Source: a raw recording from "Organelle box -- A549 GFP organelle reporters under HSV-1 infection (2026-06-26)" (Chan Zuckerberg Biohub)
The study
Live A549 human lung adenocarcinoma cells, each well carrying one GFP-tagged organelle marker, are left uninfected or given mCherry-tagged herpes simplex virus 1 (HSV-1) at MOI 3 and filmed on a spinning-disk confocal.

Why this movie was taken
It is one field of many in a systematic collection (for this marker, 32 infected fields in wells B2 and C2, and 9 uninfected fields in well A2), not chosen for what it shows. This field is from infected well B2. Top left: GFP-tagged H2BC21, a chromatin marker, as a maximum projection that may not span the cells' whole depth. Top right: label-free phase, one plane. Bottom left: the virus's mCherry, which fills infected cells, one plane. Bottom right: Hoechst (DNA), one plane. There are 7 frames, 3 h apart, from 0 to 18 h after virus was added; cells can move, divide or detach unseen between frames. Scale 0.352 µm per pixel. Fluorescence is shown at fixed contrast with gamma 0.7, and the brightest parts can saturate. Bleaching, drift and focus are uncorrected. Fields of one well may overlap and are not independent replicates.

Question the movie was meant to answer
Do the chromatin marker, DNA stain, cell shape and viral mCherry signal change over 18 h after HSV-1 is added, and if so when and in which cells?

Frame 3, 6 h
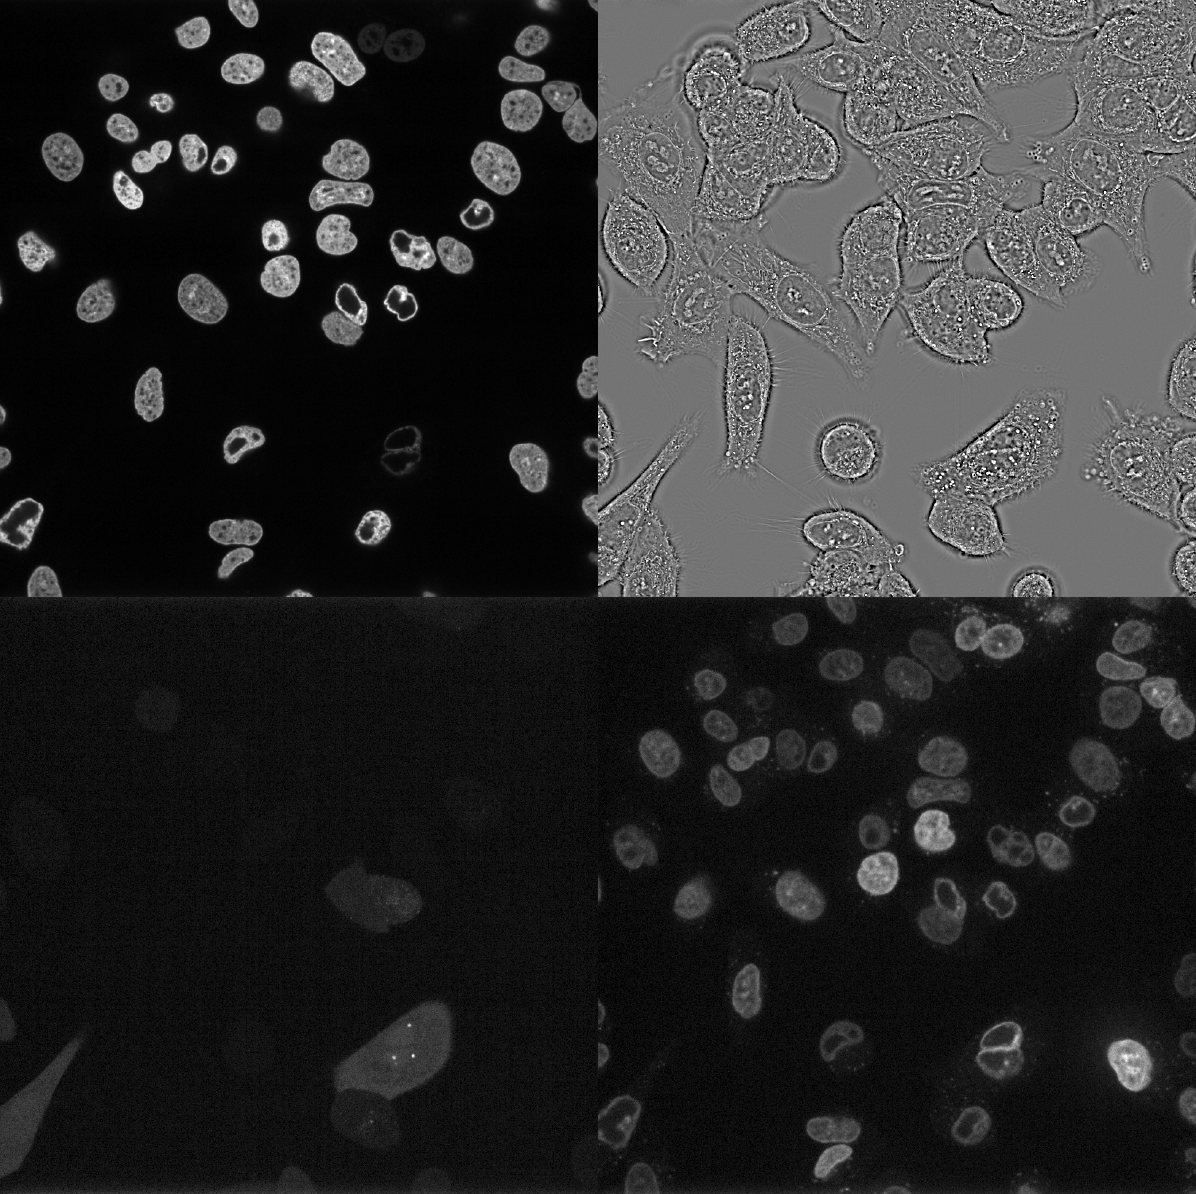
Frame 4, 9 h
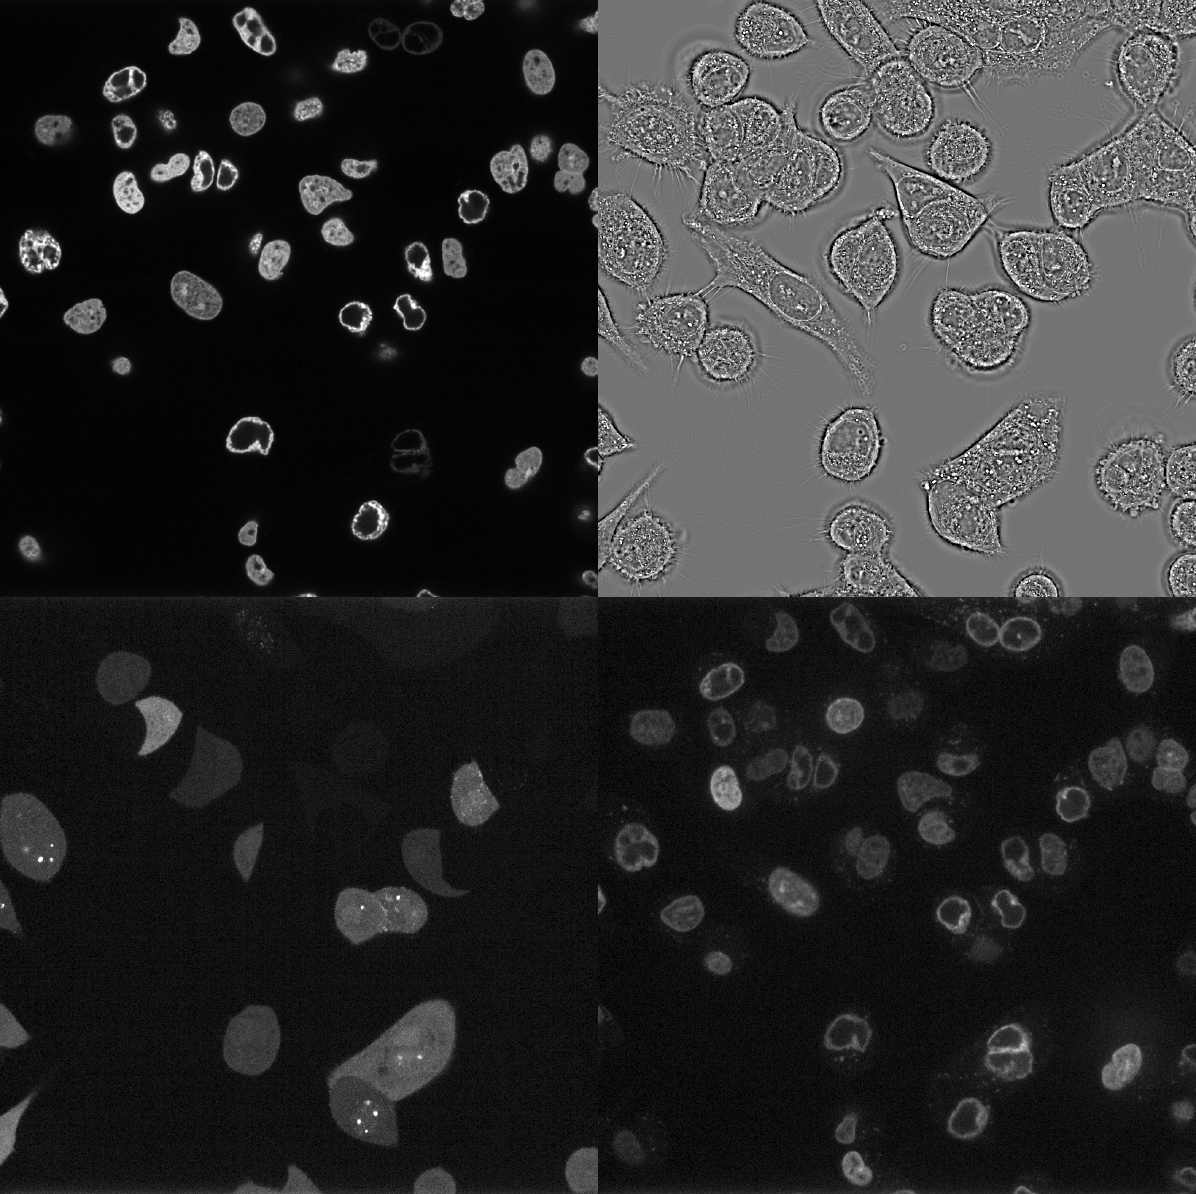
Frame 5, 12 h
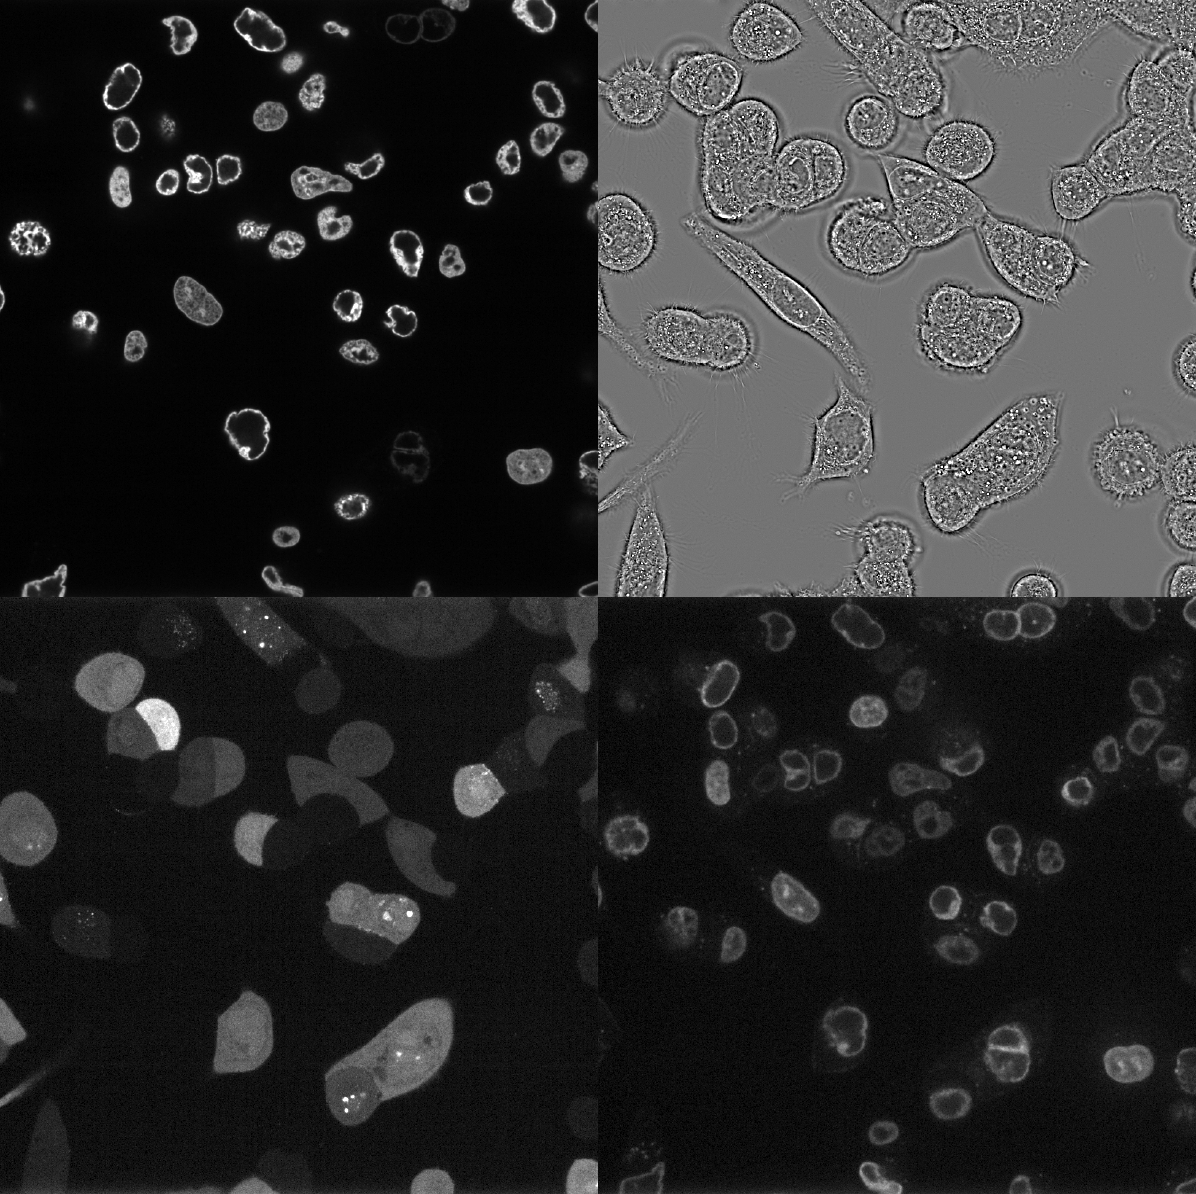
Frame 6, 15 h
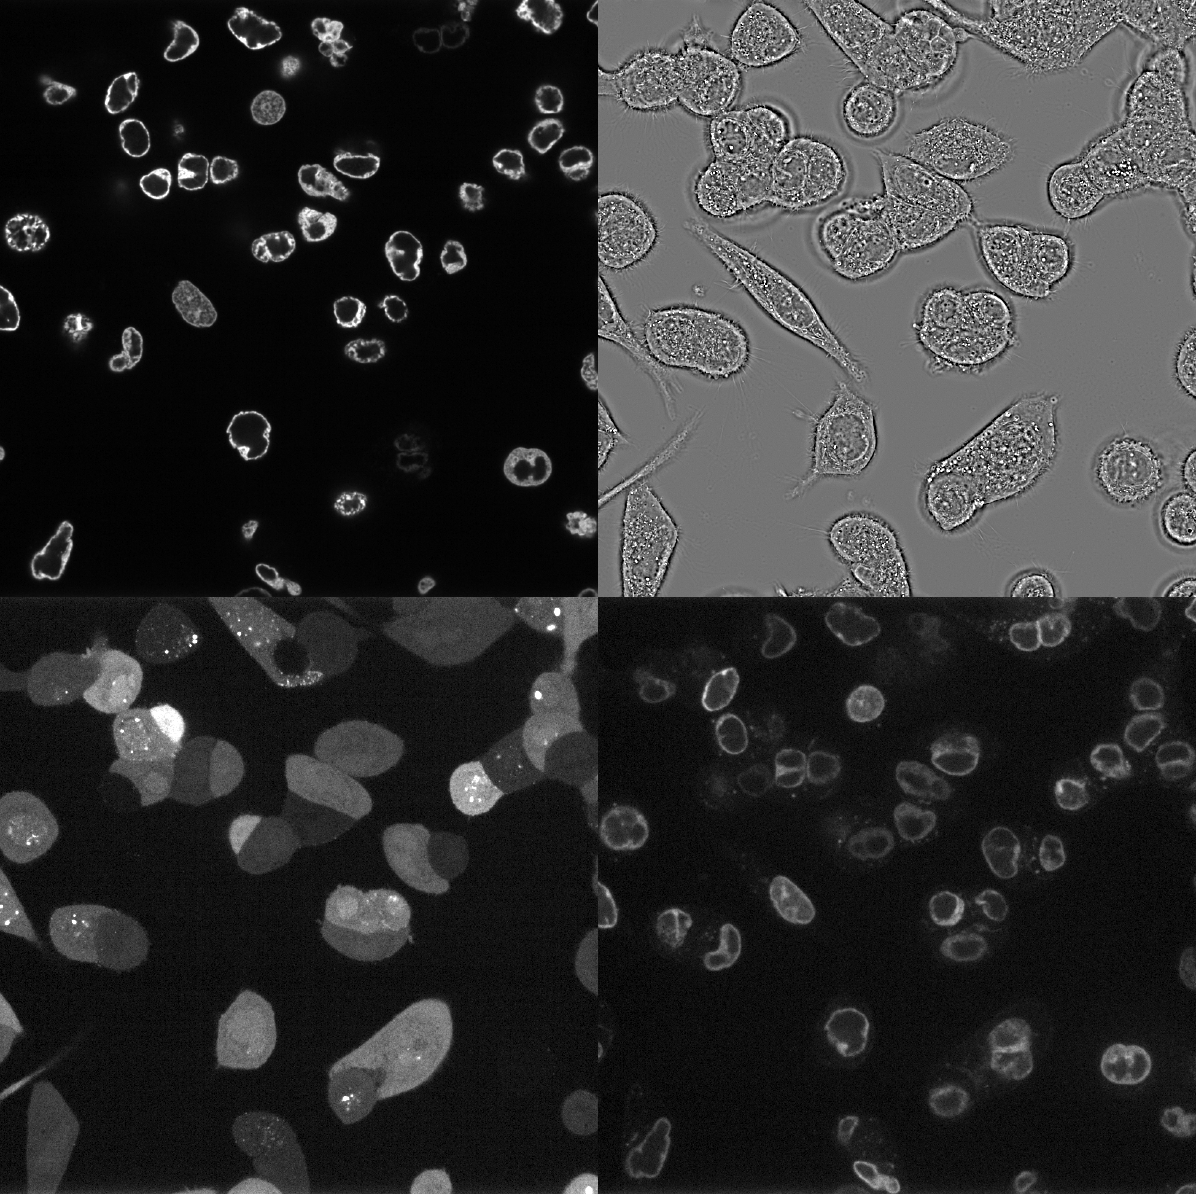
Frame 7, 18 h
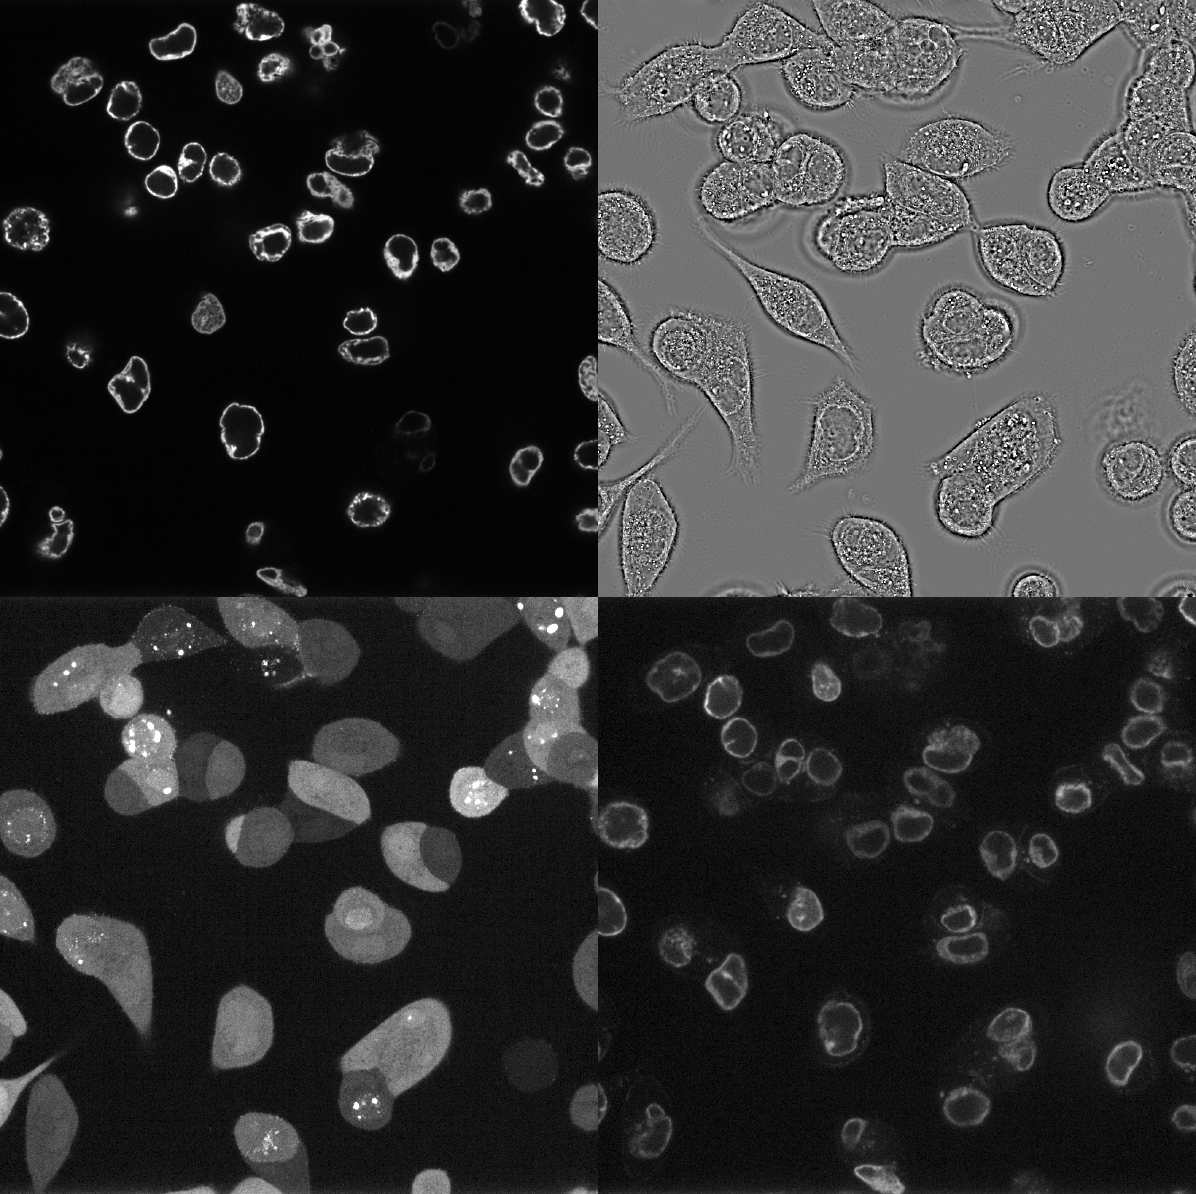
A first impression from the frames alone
Two nuclei in very different chromatin states end up in one evenly filled cell body, and one of them expands abruptly. At 12-15 h this pair holds one small, bright, clumpy nucleus and one small oval or bilobed nucleus, with a sharp mCherry step between the cells. By 18 h the mCherry step is gone, the body is one tapered outline, and the second nucleus has opened into a much larger thin shell while its partner stays compact and clumped. The loss of the step suggests cell fusion. Mismatched nuclei would fit a recent merger of cells that were infected at different times. The nuclear expansion in the same 3 h interval is new: shared viral products from the more advanced partner could have accelerated it, or the cell simply progressed on its own. Fusion is not shown, because the dimmer cell could have caught up in mCherry and the border could lie out of plane.

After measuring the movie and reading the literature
Infected cell pair evens out; fusion not shown
In one touching pair of herpes-infected cells a sharp difference in viral red fluorescence disappears between 15 and 18 h while one nucleus looks larger, but the dimmer cell catching up and flattening explains this at least as well as fusion, and that nucleus had already hollowed out before the border vanished.

This concerns one pair in one field, and the decisive test of fusion (membrane label, dye mixing, or full z-stack with frequent frames) cannot be run here.

Two A549 cells meet at about 9 h. At 12 and 15 h a sharp line divides them in viral mCherry, the left being brighter. At 18 h the line is gone and the pair forms one tapered outline. The first reader suspected fusion followed by abrupt expansion of one nucleus.

The loss of the step is seen. After inverting the display gamma, the left/right nuclear ratio falls from 3.84 to 2.10 to 1.10. A weak residue at 18 h says little, because 7 of 17 isolated nuclei's surroundings are as uneven. A neighbouring pair keeps an obvious border.

The nuclear contrast is weaker than described. In Hoechst the 'compact' left nucleus keeps its area (176, 167, 176 µm²); the GFP projection catches only 40-50% of that because it does not span the raised nucleus. The right nucleus does enlarge, but steadily: 89, 117, 165, 240 µm² from 9 h, ending near its 3 h size. Its rim/core ratio was 1.62 at 15 h and 1.65 at 18 h, so it was fully hollow while the border was intact. It then unfolded as the pair's footprint spread from 659 to 834 µm². In that interval 8 of 86 tracked nuclei grew as much. The idea that shared cytoplasm sped up hollowing was therefore tested and came out against.

Did they fuse? Catch-up predicts a ratio that falls beforehand, as seen. Shifting the left curve by about 1.9 h predicts about 230 units for the right cell; 232-278 was measured (the shift is inference). Cells not touching also even out, in 24 of 301 pairs. Against catch-up, 15 of 18 touching pairs kept their step, and only 3 of 16 comparable cells brightened at least 2.5-fold. Against fusion, a phase ring and mild mCherry decline beside the left nucleus could be a surviving border. A trio in the same field hints at mixing, but sliding fits equally. I put catch-up at 60%, fusion at 33%, overlap in depth at 7%. The cause remains untested.

No paper accompanies the record. HSV-1 mCherry onset differing by over 3 h (PMC5671993), chromatin marginalisation with nuclear enlargement, and fusion mainly by syncytial mutants are in print. Nothing new is demonstrated.

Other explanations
(1) Cell fusion between 15 and 18 h, about 33%.
FOR: sharp step lost; one outline; right cell's gain in the upper tail; residual contrast no larger than in 7 of 17 isolated nuclei's surroundings. A trio near (380,330) has its right part falling from 352 to 244 while the lower crescent rises from 170 to 274, as mixing would give, but sliding cells fit equally.
AGAINST: ratio converging beforehand; left end still domed; a phase ring on the right of the left nucleus (dark at radius 24-26 px, bright at 30, outside the Hoechst edge at about 16-18 px) coincides with a modest mCherry decline from 258 to about 225, which could be a surviving border; total mCherry rises 2.4-fold, so new synthesis is large.

(2) Overlapping cells, with the border leaving the single mCherry plane, about 7%.
FOR: one plane only; cells shift between frames.
AGAINST: both nuclei are in the Hoechst plane and intensity is even across the body.

(3) Shared viral products accelerated the right nucleus, at most 5%, nested within (1). The available test came out against it: hollowness did not change across the interval, and growth was steady from 9 h. Similar growth is not unique: 8 of 86 nuclei.

(4) Display artefact: rejected for the step (linearised values agree); accepted in large part for the 'compact' left nucleus in the GFP projection.

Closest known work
Nearest, PMC5671993 (opened at passages): HSV-1 expressing mCherry, single-cell time-lapse; onset differs by more than 3 h between cells. Same: asynchronous mCherry onset, enough for a 2 h lag. Differs: not touching pairs, no nuclear shape.

PMC6832731 (opened at passages): chromatin marginalises as replication compartments expand, and Vero nuclear volume rises from about 600 µm³ at 8 h to 1030 µm³ at 12 h. Same: hollow shell and enlargement, explained without fusion. Differs: other cell types, 3D volumes, no pairs.

PMC13556964 (opened at passages): review stating that clinical HSV-1 isolates rarely form syncytia, while syncytial mutants arise easily in vitro. Same: fusion is a known outcome. Differs: no paired-nucleus kinetics in the passages read.

PMC10892784 (abstract only): hyperfusogenic gB mediates enhanced cell-cell fusion.

PMC5473834 (abstract only): chromatin marginalisation in HSV-1 infection.

Left as new: nothing demonstrated. No paper was found on nuclei of unequal infection stage in one HSV-1 syncytium, but the search was limited and this pair does not establish one.

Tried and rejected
- Residual mCherry contrast at 18 h as proof of a membrane: fits varied with scan line and puncta, and isolated cells show as much in 7 of 17 cases.
- Phase ring outside the left nucleus as a cell border: a ring is present in the radial average, but a polar unwrap gave no decisive arc. Kept as weak evidence against fusion.
- One-sided 'within 1.2-fold' count included reversed pairs; redone two-sided. At 15-18 h near 3/18 against far 24/301, Fisher p = 0.19; at 12-15 h near 0/8 against far 30/196, p = 0.61. Pairs share cells, so p values are descriptive.
- Crops of other converging pairs: tracking and overlap unreliable in clusters.
- Uninfected area changes: dominated by tracking and focus noise. Uninfected rim/core values (median 0.86) lie below most bright infected nuclei, so that measure detects hollowing.

